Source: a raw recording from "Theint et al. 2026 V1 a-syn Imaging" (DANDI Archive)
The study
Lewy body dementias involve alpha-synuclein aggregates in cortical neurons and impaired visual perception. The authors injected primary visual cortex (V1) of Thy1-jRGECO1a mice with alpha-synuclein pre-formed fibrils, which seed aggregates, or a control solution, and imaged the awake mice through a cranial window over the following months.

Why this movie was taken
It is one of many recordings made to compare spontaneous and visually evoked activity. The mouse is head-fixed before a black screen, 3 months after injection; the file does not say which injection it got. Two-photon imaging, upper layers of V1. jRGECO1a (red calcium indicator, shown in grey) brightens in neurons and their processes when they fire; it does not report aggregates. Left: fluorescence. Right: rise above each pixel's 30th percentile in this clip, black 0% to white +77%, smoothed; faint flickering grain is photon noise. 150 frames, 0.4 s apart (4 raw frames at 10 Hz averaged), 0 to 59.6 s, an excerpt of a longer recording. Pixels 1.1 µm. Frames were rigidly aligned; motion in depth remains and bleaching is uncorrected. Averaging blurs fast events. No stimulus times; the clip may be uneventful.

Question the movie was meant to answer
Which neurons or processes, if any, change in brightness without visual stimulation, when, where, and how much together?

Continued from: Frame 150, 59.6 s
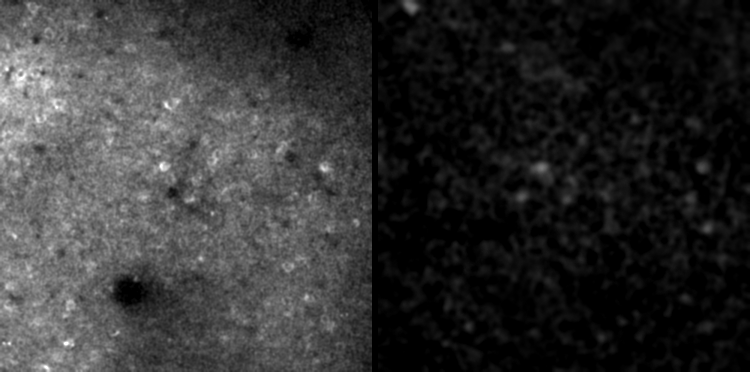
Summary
Pyramidal neurons in upper V1 keep firing without a visual stimulus, probably because recurrent input and arousal can bring them to threshold. Spikes admit calcium, which brightens jRGECO1a until it is cleared; in Thy1-jRGECO1a mice the signal halves within about 110 to 180 ms [PMC6181368], so signals lasting a second or more imply continued spiking.

Activity was mostly sparse, with small, shifting groups around 7.6 s and from 12.4 to 13.6 s. From 20.0 to 27.6 s the cortex was busiest: three staggered bouts peaked near 22.0, 24.0 and 25.6 s, each with a neuropil rise, probably from shared synaptic drive, plus tissue movement from 24.8 to 27.2 s. As the neuropil fell at 27.6 s, an upper-left-edge neuron still fired strongly.

Near silence then alternated with weaker field-wide rises at 34.0, 38.0 and 39.2 s, and a larger one from 42.4 to 44.4 s. One neuron burst largely alone at 31.2 and 36.4 s, and a small mid-field group fired repeatedly from 44.4 to 50.0 s. After 52 s only weak rises and sparse firing remained. The movie cannot show aggregates or whether alpha-synuclein altered this activity.

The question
The movie answers much of it. Scattered neurons brightened throughout, usually for 0.4 to 2 s, several beyond +77%, while most visible cells stayed near baseline. The best evidence is strong cells over low neuropil in steady tissue (22.4, 31.2, 34.8, 41.2, 45.2 s). Firing was partly shared: groups of roughly four to ten cells overlapped, with changing membership (12.4 to 13.6, 22.0, 25.6, 46.4 to 48.0 s). Among 23 clearly active cell bodies, pairwise correlation averaged only 0.03 after local background was removed, but reached 0.72 for one neighbouring mid-field pair. No single fixed ensemble was evident.

Neuropil rises were often field-wide, up to about 16% above the usual level. Dark gaps in the tissue blurred clearly only at 15.6 to 16.0, 24.8 to 27.2, 42.4 and 54.0 s, so motion is the main concern there; a smaller change in depth probably accompanied 42.8 to 44.4 s. Individual processes were not resolved convincingly.

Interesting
First, strong firing and neuropil signal separate: neurons burst at 31.2 and 36.4 s over low neuropil, whereas rises at 5.2, 52.4 and 55.6 s recruited few cells. Somatic output and local synaptic activity may be only loosely coupled. Confidence is moderate; a calcium-independent second marker would test it.

Second, a neuron just above the vessel burst at 22.0 s and then five times from 44.4 to 50.0 s, with neighbours at 46.4 and 47.6 s but largely alone at 50.0 s. It could be unusually excitable or receive strong recurring input. Confidence is good that it fired repeatedly, low on cause. Longer recordings, then targeted electrophysiology and post-mortem aggregate staining, could distinguish these and test any link to pathology.

Third, tissue movement accompanied some larger rises (24.8 to 27.2 and 42.4 s) but not all: the rise at 22.0 s came in steady tissue, and movement at 15.6 to 16.0 and 54.0 s came without a large rise. Arousal or locomotion may drive both at times. Confidence that motion does not explain every rise is good, in the cause low. Pupil and running records aligned to motion estimates, with fast volumetric imaging, would separate neural drive from lost focus.

